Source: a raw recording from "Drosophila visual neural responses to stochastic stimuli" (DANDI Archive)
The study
The authors alter ion channel expression in single cell types of the fly's motion-detection circuit and ask how the timing of excitatory and inhibitory inputs to the direction-selective T4 and T5 cells relates to the speed tuning of motion detection.

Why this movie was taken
It is one of many recordings of neurons imaged while flies viewed visual stimuli; nobody chose it for what it shows. It films the optic lobe of a living female Drosophila melanogaster by two-photon microscopy (930 nm excitation). Mi1 neurons, excitatory medulla inputs to T4, carry GCaMP6f (brighter when calcium rises) and a dominant-negative eag potassium channel. Control flies without it are in the same collection. One grey fluorescence panel; no structures are labelled. The clip covers 0 to 59.69 s in 195 frames, about 0.31 s apart, each averaging 4 raw frames (949-1728 of 10105), so faster changes are blurred. Times assume the stated 13 Hz; the series header says 3 Hz, taken to be an error. Stimulus content and times are not stored; horizontal stripes or uniform flicker are probably stray stimulus light. Frames appear already motion-corrected, which can leave black margins and jumps; bleaching is uncorrected. Smoothing 1 px, fixed contrast, gamma 0.9, enlarged 2x; scale not recorded; the picture may be rotated or mirrored.

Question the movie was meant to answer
How does calcium in Mi1 neurons carrying the dominant-negative eag channel behave over time during visual stimulation?

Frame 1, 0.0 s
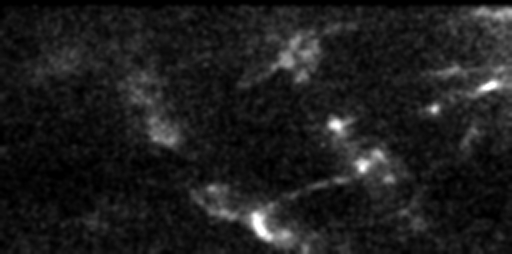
Mi1 neurons carry the ON signal through the fly's medulla, one per visual column, with arbors in layers M1, M5 and M9-10 strung along a thin neurite. From other work, photoreceptors inhibit L1 when light rises, so L1 releases less glutamate. That glutamate acts through the chloride channel GluClα, but ON cells survive losing it cell by cell, and GABA receptors contribute too (PMC6845231). Brightening thus depolarizes Mi1 by more than one synapse, calcium enters, and its terminals release acetylcholine onto T4 dendrites in M10. Mi1 signals largely with graded voltage, so potassium currents should shape how fast each response rises and decays. Here dominant-negative Eag subunits should weaken Eag current, probably altering repolarization and the timing of T4's excitation; only a comparison with control flies could show that.

GCaMP6f marks knotty tufts, probably synaptic arbors, and a fine neurite runs between two bright clusters, as expected of a columnar cell cut obliquely. The tufts lie in two roughly parallel curved rows, as arbors of neighbouring columns do at two depths; which two layers these are cannot be told from this plane. Several compact varicosities and one curved process are bright while other arbors are dim. This could reflect local calcium, but also reporter level, membrane thickness or focus. The clip starts over a minute into the recording, so the cells may already be responding to the stimulus, and this frame is not a certain resting baseline.

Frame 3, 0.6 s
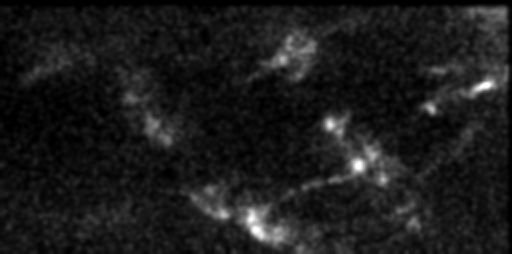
The Mi1 arbors dim together at 0.3 s and partly recover by 0.6 s, most likely because the brain moves through the imaging plane. The arbors slide sideways several times farther than usual within these two steps, and the arbor beside the lower cluster shows a ring at 0.3 s that is lost at 0.6 s. A calcium change should alter an arbor's brightness without redrawing it. In other fly preparations, muscle contractions and gut pumping move the brain by microns, enough to swap which slice of a thin arbor is sampled. A faint, long neurite also comes into view near the thin, bright processes, but it is so close to the noise that this says little about depth.

By 0.6 s the curved process remains dimmer than at the start while the varicosity at the end of the connecting neurite is slightly brighter. These opposite changes accompany the movement, so neither can be credited to calcium. Mi1 light responses typically peak within about 100 ms, so averaging over 0.31 s could also hide brief signals. The lack of a clear response therefore does not mean the cells are silent.

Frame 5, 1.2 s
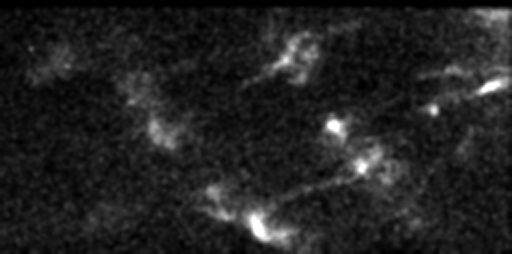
Many Mi1 arbors brighten here, the first sign of a shared calcium rise. The compact varicosity above the connecting neurite gains about half its brightness between 0.6 and 1.2 s, and the lower cluster, the curved process and its bead gain smaller amounts. Stray stimulus light also rises at 1.2 s, but the gain remains after the dark background is subtracted. If the light shown to the fly brightened too, L1 inhibition would ease and Mi1 would depolarize.

The rise is not uniform. The varicosity at the neurite's end holds steady and its compact neighbour dims slightly, although graded depolarization should reach every arbor of one Mi1. Neighbouring columns can see different light, which could explain the mismatch. Movement is an alternative: nearly all the arbors shift in the same direction, and a second thin process beside the brightest one shows along more of its length, probably because the plane now cuts it differently. Nothing here reports on Eag.

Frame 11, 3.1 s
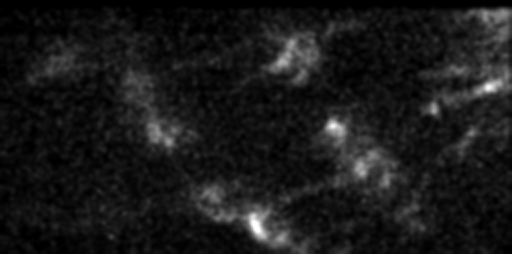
The Mi1 arbors reach a broad peak near 1.5 s, the strongest shared candidate for calcium so far. The uppermost tuft, the dim arbor, the lower cluster and the upper varicosity are all bright then, and most stay bright at 1.8 s after the stray light has fallen back, so stray light alone does not explain it. The upper varicosity then loses about 30% of its brightness over one second while its pronged outline and the ring-shaped arbor beside it remain recognisable. A decline at this pace fits calcium clearance plus GCaMP6f decay. The varicosity at the neurite's end falls only later, so local calcium or a small focus shift may contribute at either site.

By 3.1 s the end varicosity fades sharply, the ring loses definition, the bead near the curved process weakens, and a faint process appears beside the uppermost tuft. Changed outlines point to the brain shifting again, although the flickering stray light shows that a varying stimulus is still on. The content of that stimulus is unknown, so the peak cannot be assigned to a particular brightening.

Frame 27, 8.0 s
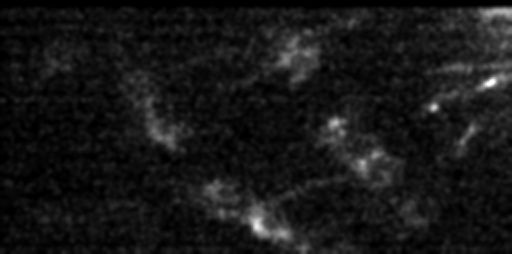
The Mi1 arbors rebound briefly and then lose signal together, probably because the stimulus has changed. Until 3.4 s the stray light flickers from frame to frame; from then it is steady on average, with only fine stripes, so the fly has probably entered a steadier epoch. Around 4.6 s both varicosities brighten with the end varicosity's compact neighbour, and the connecting neurite is sharp and continuous to the lower cluster, strengthening the case that these arbors belong to one Mi1. This rebound comes about a second after the flicker ends, so flicker does not drive it directly. A second neurite sharpens below the uppermost tuft as the short process beside the brightest one nearly vanishes, so tissue tilt remains possible.

From 5 to 8 s both varicosities, the neighbour, the connecting neurite and the outlying diffuse arbor sink to roughly two thirds of their 4.9 s level. Lower calcium as Mi1 repolarizes in unchanging light could explain a fall this broad, while the lower cluster loses less. A slow slip in depth could do the same, and its short process returning by 8.0 s suggests that the plane is not quite the same.

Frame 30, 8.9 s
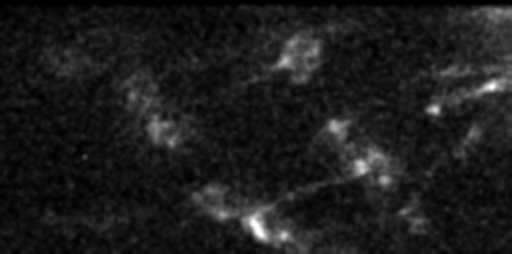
The Mi1 arbors brighten together as flickering light returns, the clearest sign so far of a stimulus response. At 8.3 s nearly every arbor is at its lowest and the connecting neurite all but vanishes. Stray light begins to flicker from frame to frame at about 8.4 s, and by 8.6 s the upper varicosity, the bead and the connecting neurite are much brighter. The end varicosity and its compact neighbour follow by 8.9 s. From other work, each brightening should lift L1's inhibition of Mi1, so fluctuating light would repeatedly let calcium in; GCaMP6f is slow enough to sum such events.

The upper varicosity peaks at 8.6 s and falls back while the end varicosity is still rising, so the sites differ in time course. The neurite's loss and return could be GCaMP6f sinking to and climbing from a low calcium level, but the plane may also have sharpened, since the uppermost tuft resolves into a ring joined to its own neurite, probably fine branches around the rim of a columnar arbor. A single onset cannot separate calcium from movement that happens to coincide with it.

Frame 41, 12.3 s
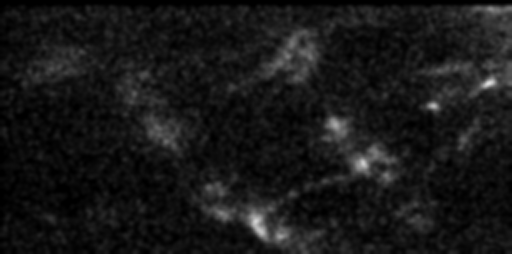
The Mi1 arbors stay bright for about 2.5 s of flickering light and then dim broadly between 11.1 and 12.0 s, the best candidate yet for a shared fall in calcium. Both varicosities, the lower cluster, the uppermost tuft, the curved process and its bead all take part, most losing a third or more of their brightness. The upper varicosity had been strongest at 11.1 s. The stray light keeps flickering throughout, so the end of the stimulus does not cause the drop. A dark spell in that stimulus could hyperpolarize Mi1 through L1, or the response could be adapting; neither can be confirmed without knowing what the fly saw.

The connecting neurite dims as well but stays continuous, so that region did not simply leave the plane. The outlying diffuse arbor does not join the fall, and the thin process beside the brightest one vanishes at 11.7 s and returns by 12.3 s, so depth still changes somewhere. By 12.3 s both varicosities recover slightly while the lower cluster stays dim. From 10.2 to 11.1 s the uppermost tuft shows neurite on both sides, fitting an arbor strung along a columnar axon rather than ending it.

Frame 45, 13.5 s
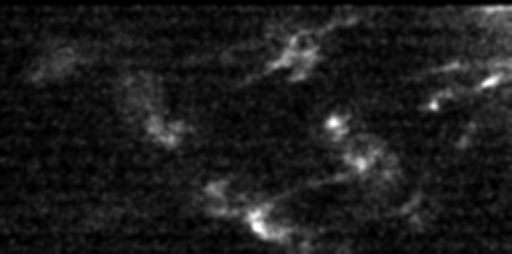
The Mi1 arbors alternate between dim and bright, mostly because the tissue moves, during the last second of flickering light. At 12.9 s nearly every site brightens from its 12.6 s level, including both varicosities, the lower cluster, the curved process and its bead. The arbors jump sideways by the same amount at 12.9 and 13.5 s and lie back in place at 12.6 and 13.2 s, so the brain is probably rocking. The upper varicosity and the uppermost tuft's far neurite are clearest in the displaced frames, again showing neurite on both sides of that tuft. A neurite that breaks up and re-forms within 0.6 s fits motion during the averaged frames, which would smear a compact varicosity and lower its peak without any change in calcium.

The lower cluster and the end varicosity rise at 12.9 s and keep that gain at 13.2 s while the connecting neurite is broken, so some of the recovery outlasts the rocking. Renewed calcium entry after the preceding dip could explain it. The faster swings probably say little about Mi1 voltage or Eag.

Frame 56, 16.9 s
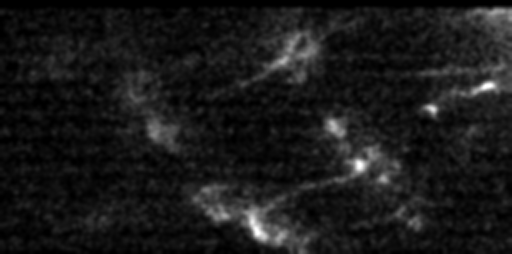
The Mi1 arbors diverge as the stray light turns steady and striped at about 13.4 s. The outlying diffuse arbor falls to about half its 13.5 s brightness by 16.9 s and the upper varicosity loses about a quarter, as calcium would if flickering light had been driving them. The end varicosity does the opposite: it is weak at 14.2 and 14.8 s, partly recovers at 15.4 s, fades at 15.7 s, then is compact and brightest by 16.9 s. The connecting neurite follows it, ending as a sharp, continuous line. This late rise happens in steady light, so flicker does not drive it.

Movement in depth is a good explanation for that rise. By 16.9 s the uppermost tuft shows more of its neurite on the side toward the dim arbors and less on the other, and the thin process beside the brightest one lengthens. Calcium cannot trade one stretch of neurite for another, so the tissue has probably tilted or slid through the plane. The lower cluster changes little, but its brightest core is near the display's ceiling, so a modest calcium change there could go unseen. No Eag effect can be inferred.

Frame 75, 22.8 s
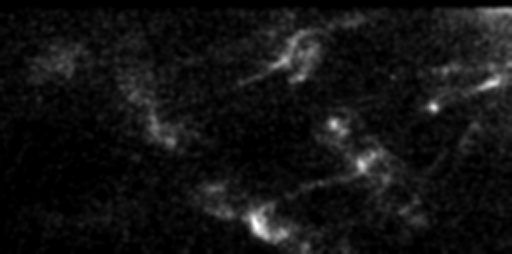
Several linked Mi1 arbors brighten together through the first half of a new flickering epoch, a repeat of the rise seen when flicker last returned. The end varicosity, its compact neighbour, the ring around them and the connecting neurite are all weak at 17.5 s. They strengthen from about 18.2 s, as the stray light is about to start flickering, and stay high from 18.8 to 20.6 s. The neighbour peaks at 19.7 s and the neurite about half a second later; by 21.8 s all have declined although the flicker continues. Depolarization spreading along one Mi1 could raise calcium in all of them, and adaptation could then bring it down.

The outlying diffuse arbor rises later, from 21.2 s, and stays bright to 22.8 s, so columns or depths may differ in timing. The upper varicosity and the lower cluster change little; part of the cluster is too bright for the display to show a further rise. Movement is still present, since a thin process below the bead is longer by 22.8 s while the thin neurite beside the brightest process breaks into fragments. The uppermost tuft again resolves into a loop with neurite on both sides, supporting a columnar axon passing through it. Nothing isolates Eag.

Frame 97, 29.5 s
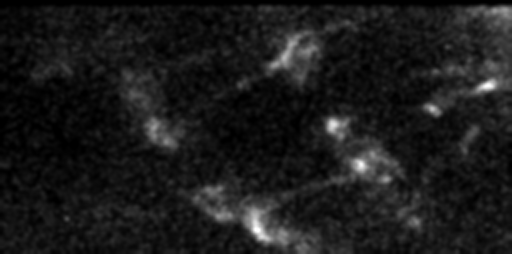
The Mi1 arbors linked by the connecting neurite dim through a steady epoch and brighten as flicker returns, in line with the light-locked rhythm seen twice before. Flicker ends at about 23.4 s, and both varicosities, the bead and the outlying diffuse arbor drop within a frame or two. Apart from a brief rebound at 24.9 s, the linked arbors keep sinking and are weakest at 27.4 s, when the end varicosity's neighbour and the connecting neurite almost vanish. Reduced calcium in steady light fits this slow, shared fall, and GCaMP6f is dim enough at low calcium for a thin neurite to sink into noise.

Recovery is partial by 28.3 s and slips back at 28.9 s, just after flicker resumes at about 28.4 s; by 29.5 s both varicosities are bright and compact and the neurite is continuous. The early part of the recovery precedes the flicker, so light is not its only cause. The uppermost tuft keeps its loop at 27.4 s, so blur across the whole field is unlikely, but it shows more neurite on one side and less on the other, which favours some tilt. No Eag effect can be inferred.

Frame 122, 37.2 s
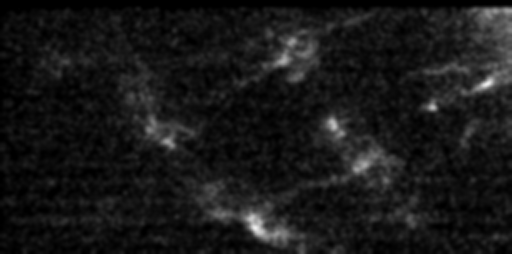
The Mi1 arbors around the connecting neurite stay bright through the flicker and then fade in steady light, repeating the earlier cycle. The neurite and the end varicosity's neighbour are strongest between 30.5 and 32.0 s, and the outlying diffuse arbor peaks at 32.9 s. Stray light turns steady and striped at about 33.4 s. After a short delay the neurite falls to about half its average by 36.0 s, the neighbour weakens, the diffuse arbor loses more than half its peak, and the end varicosity is dim and elongated by 35.7 to 37.2 s. A calcium decline as Mi1's drive is withdrawn would produce this order: bright in flicker, dim in steady light. The outlying arbor's coming and going therefore fits the light cycle better than slow drift.

The sites are not in step. The upper varicosity peaks at 33.2 s, and the bead is brightest at 33.8 s, just after flicker ends. The lower cluster stays bright throughout, though its core is too bright for small changes to show. The end varicosity's new shape also suggests another depth through the same terminal. Nothing here reports on Eag.

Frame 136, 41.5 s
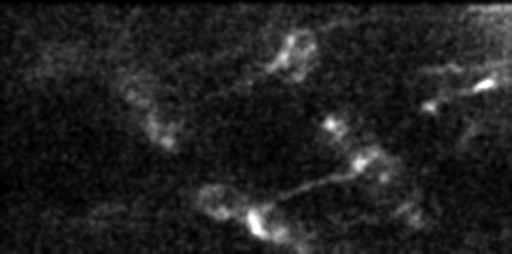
The Mi1 arbors around the connecting neurite brighten again when flickering light resumes, the fourth such rise. The linked arbors are weakest from 37.5 to 38.2 s, and stray light begins to flicker at about 38.4 s. By 39.1 s the neurite, the end varicosity and its compact neighbour are well above their low point and they remain so to 41.5 s. This is slower than Mi1's voltage response to a single flash, but it suits calcium building up over repeated brightenings and reported by a slow indicator. Recurrence at the same phase of the light makes coincidental focus change a poorer explanation.

The sites do not rise together. The upper varicosity remains diffuse until 40.0 s and is brighter and more compact from 40.3 s, when the curved process and bead also intensify. Different columns may receive different light, or the plane may settle over those seconds: beside the lower cluster a ring of fine branches resolves, and such new detail favours some refocusing. The lower cluster itself brightens only modestly. No Eag effect can be inferred from one fly.

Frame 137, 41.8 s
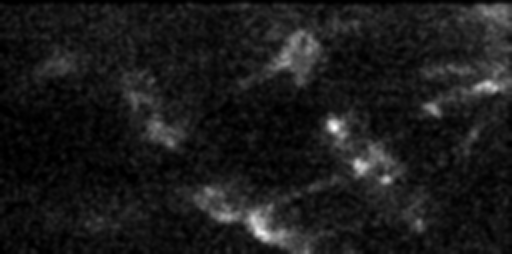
The Mi1 arbors change unevenly within one 0.3 s step, probably because the brain moves slightly, while the flickering stimulus continues. A flash of stray light brightened the preceding frame, so part of the apparent loss is that light ending. With it removed, the curved process still loses about a quarter and the lower cluster about a sixth of its signal. The connecting neurite breaks into fragments, and the uppermost tuft loses its open loop and the neurite on its far side. The arbors also shift sideways by about twice the usual step. The redrawing is no larger than in many other steps, so this is ordinary movement rather than an exceptional jolt.

The compact sites go the other way: the small neighbour of the end varicosity brightens by about a quarter and the upper varicosity by about a tenth, while the end varicosity dims slightly and changes shape. Local calcium could rise at those two sites, but they may simply extend through more depth than the thin neurite. A single step does not undo the earlier case for a rise linked to flicker, and it reveals nothing about Eag.

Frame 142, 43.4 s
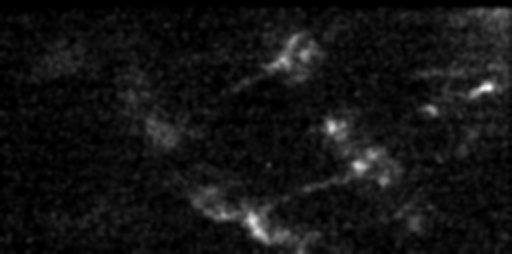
The end varicosity, its compact neighbour and the connecting neurite brighten together near the end of the flicker, a plausible calcium rise in one Mi1. All three are high from 42.5 to 43.1 s and fall together at 43.4 s, a course slow enough for GCaMP6f to follow. The fall comes as the stray light turns from flickering to steady, so losing the flicker's drive could contribute, although one frame cannot establish the order. Dim tissue between arbors also looks brighter at 42.8 s, from stray light, but the three sites are just as bright at 42.5 and 43.1 s without it.

The upper varicosity drops at 42.2 s, recovers by 42.5 s and fades again by 43.1 s, matching them only in part. The lower cluster does not join the rise. Focus also changes: the uppermost tuft regains its branched loop and shows more neurite on the side toward the dim arbors, while the curved process tightens into a bright core in one step at 42.2 s as the faint process below its bead begins to fade. Nothing here isolates Eag.

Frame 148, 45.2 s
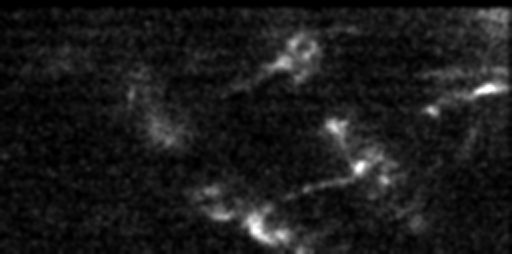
The Mi1 arbors brighten briefly in steady light, so flicker cannot be the cause. Stray light has been steady and striped since about 43.4 s. The upper varicosity is dim and diffuse at 44.3 s and strongest at 44.9 s, the compact neighbour peaks at the same time, and the end varicosity peaks at 45.2 s with the connecting neurite. If they share a cell, graded depolarization should reach them almost equally over so short a distance, so the staggered peaks suit focus or local calcium entry better than a common voltage change. Focus is favoured because, at 45.2 s, the uppermost tuft's loop sharpens, the curved process lengthens toward its bead, and the neurite strengthens near its end but breaks near the lower cluster.

By 45.2 s a thin process runs from the upper varicosity down to the one at the neurite's end, hinted at 44.0 s. Fine branches fill the gap between them in averages of the earlier frames too, so the two sit in adjoining arbors of one row. Whether they are one Mi1 or neighbours in adjacent columns cannot be told at this resolution. The outlying diffuse arbor stays dim, as in earlier steady epochs. No Eag effect can be inferred.

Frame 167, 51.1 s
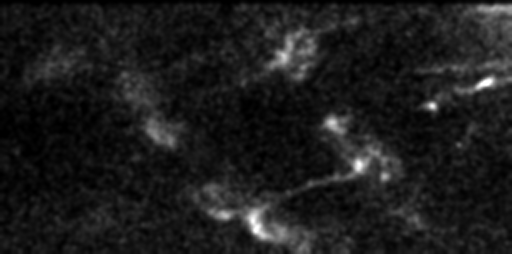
The Mi1 arbors fade in steady light and brighten again in flicker, the fifth rise of this kind. The end varicosity, its neighbour and the bead are dim by 47.1 s, and the linked arbors reach their low point at 48.3 s, just before the stray light begins to flicker at about 48.4 s. The end varicosity, its neighbour and the connecting neurite then climb to a peak at 50.2 to 50.5 s, roughly double their low level at the two compact sites. Faint stripes belong to the steady epochs, so they mark stimulus timing rather than chance. A calcium rise repeated after five flicker onsets is hard to dismiss as unrelated movement.

Movement is nevertheless strong here. From 48.3 to 50.5 s the arbors jump sideways by more than twice the usual step, so the fly may move in response to the flicker and add to the brightness change. At 50.2 s the curved process and bead are broad and dim while running nearly unbroken into each other; by 51.1 s both are compact and bright. The bead is therefore probably a varicosity on that neurite. The lower cluster changes little, and no Eag effect can be inferred.

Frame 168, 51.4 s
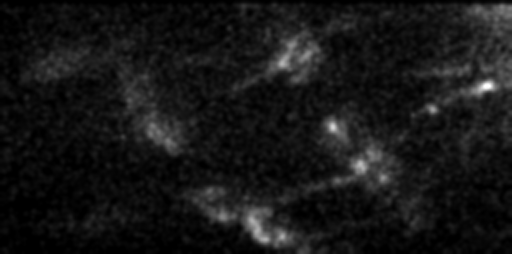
The Mi1 arbors soften within one 0.3 s step, probably because the brain jolts in depth or moves during the averaged frames, much as at 41.8 s. The connecting neurite goes from a fine continuous line to a faint, broad one that nearly disappears toward the lower cluster. The end varicosity and lower cluster dim and spread. Calcium clearance could lower their brightness this quickly, but would not widen the neurite or redraw the arbors.

The uppermost tuft instead shows more of its neurite on the side toward the dim arbors, so a general calcium fall is a poor fit. The upper varicosity keeps a bright core but loses its side prong, and the curved process stays bright while its bead dims. A faint process now trails beyond that bead toward the end varicosity's tuft, supporting the bead as a swelling along a neurite rather than its tip. No light response or Eag effect can be separated from this movement.

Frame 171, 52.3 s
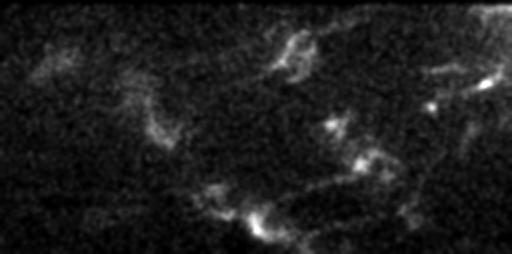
The Mi1 arbors recover from the brief dimming while the flickering stimulus continues, and a second neurite stands out. By 52.3 s a faint process leaves the lower cluster roughly parallel to the connecting neurite and reaches a small arbor beyond the end varicosity's tuft, where another thin process rises. The same process is present, fainter, when earlier frames are averaged, so it is a lasting structure. Parallel neurites joining the same two rows of arbors are what neighbouring columnar Mi1 cells should show. The lower cluster therefore probably combines arbors of more than one cell, so its brightness need not follow one cell's voltage.

The end varicosity and lower cluster brighten by 51.7 s and stay bright, a course that calcium entry could produce. However, the connecting neurite is sharp but broken at 51.7 s and continuous by 52.0 s, and the uppermost tuft swaps visible neurite from one side to the other, so refocusing explains much of this step. The upper varicosity weakens, then regains a bright, forked form only at 52.3 s. The process trailing beyond the bead is too faint after 51.4 s to follow. No Eag effect can be inferred.

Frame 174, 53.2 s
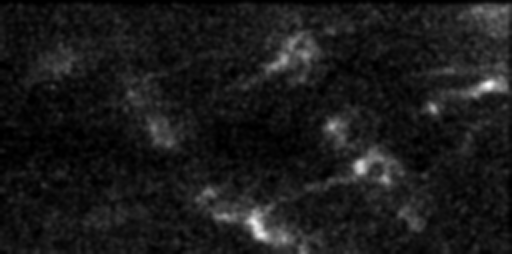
The linked Mi1 arbors hold their raised signal to the end of the flicker, while small movements continue. The end varicosity, its compact neighbour and the connecting neurite stay at or above their average through 53.2 s, and the outlying diffuse arbor is bright, as in the later part of earlier flicker epochs. A sustained calcium level driven by repeated brightenings could explain this. The second neurite leaving the lower cluster is too faint to follow from 52.6 s, while the connecting neurite is sharpest at 52.9 s and then thins.

The upper varicosity loses its fork and is much weaker by 53.2 s, as falling calcium might cause, but the end varicosity is bright then and its tuft resolves into a small ring of branches. Opposite changes alongside new outlines favour tilt over a common voltage change, although local calcium clearance at the upper site remains possible. The curved process stretches toward its bead at 52.6 and 52.9 s, again suggesting they share a neurite, then broadens as the bead dims. Nothing here separates an Eag effect.

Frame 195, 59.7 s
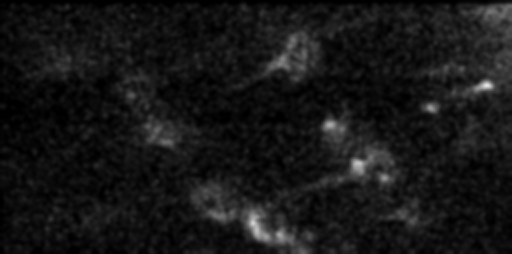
The Mi1 arbors lose signal soon after the flicker ends, the last full turn of the light-locked cycle. Stray light turns steady at about 53.4 s, and at 54.5 s the upper varicosity, lower cluster, connecting neurite, curved process, uppermost tuft and dim arbor all dim in one step. The lower cluster and curved process recover by 55.7 s, whereas the end varicosity, its neighbour and the neurite stay mostly low to 57.8 s. The slow part fits reduced calcium in steady light. The sharp dip comes with unusually changed outlines from 54.8 to 55.4 s, so the brain probably also leaves its usual depth for about a second.

A process below the bead appears by 54.2 s, stays visible to 58.5 s and is gone at 59.7 s, when the ring around the end varicosity resolves again. At 58.5 s a continuous process again joins the curved process to its bead, strengthening that link. Flicker resumes at about 58.4 s; the neighbour recovers, but in the last two frames the curved process, bead, lower cluster and uppermost tuft dim while the end varicosity stays near its average, too short a stretch to judge another response.

Across this minute a weak rhythm follows the stimulus in some arbors, but Eag's role would need stimulus content and matched control flies.

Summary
Mi1 neurons carry the ON signal through each visual column. From other work, brightening reduces L1's glutamate release, which inhibits ON cells through GluClα, with GABA receptors also contributing (PMC6845231). Mi1 then depolarizes, calcium enters and its terminals excite T4. GCaMP6f reports that calcium, while dominant-negative Eag should weaken a potassium current that helps Mi1 repolarize.

The same arbors persist through the minute, in two curved rows joined by thin, roughly parallel neurites, as columnar cells should be (0.0, 8.9, 52.3 s). Stray light reveals the stimulus cycle: 5 s of frame-to-frame flicker alternate with 5 s that are steady on average and finely striped, with flicker starting near 8.4, 18.4, 28.4, 38.4, 48.4 and 58.4 s. The end varicosity, its compact neighbour, the connecting neurite and the outlying diffuse arbor rise and fall with the same 10 s period. Movement is superimposed, with sideways shifts and changed outlines (0.6, 12.9, 48.3-50.5, 54.8 s). Bright tissue averages about 10% dimmer in the last 10 s than in the first, so bleaching or drift is modest.

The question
The movie gives a partial answer. Calcium probably follows the stimulus cycle weakly: from flicker to steady light the signal is about 30% higher at the neighbour, 26% in the connecting neurite, 14% at the end varicosity and 40% in the diffuse arbor. The rise takes one to three seconds, fades slowly and is lowest just before the next flicker. The lower cluster and curved process show almost no rhythm, but their cores often exceed the display range. All five other recordings examined, two control flies and three with dominant-negative Eag, share the 10 s light cycle, and their Mi1 signal is higher during flicker, by about twofold in one control. They also follow single flickers within about 0.3 s, which is not detectable here. Movement locked to the stimulus could contribute, because the tissue shifts more during flicker. Since both genotypes respond and the planes differ, whether weakened Eag alters response size or timing is not answered; that needs stimulus content, unaveraged frames and more matched controls.

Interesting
First, compact varicosities often outshine their connecting neurite (0.0, 29.5, 59.7 s). They could concentrate calcium channels at synapses, or simply contain more reporter. Confidence is high in the pattern, low in the cause. Co-expressing tdTomato and an active-zone marker would test this.

Second, the uppermost tuft repeatedly resolves into a loop of branches around a dim centre (8.9, 45.2 s), and ring-shaped arbors recur along one row in other flies of the collection. Mi1 branches may wrap other neurites within a column. Confidence is high in the loop, low in its partners. Sparse labelling with a neuropil stain, or comparison with connectome reconstructions, could identify its centre and layer.

Third, arbors differ in how they follow the cycle: the connecting neurite and neighbour peak one to three seconds after flicker begins, the outlying arbor later, while the upper varicosity is irregular. Columns may see different light, layers may differ, or the fly may move its brain when flicker starts; in other flies, octopamine released during locomotion is thought to enhance responses of motion-sensitive neurons (PMC3810598). Confidence is moderate in the timing differences, low in their cause. Filming the legs and proboscis while imaging volumes with a calcium-insensitive marker would separate motion from calcium.

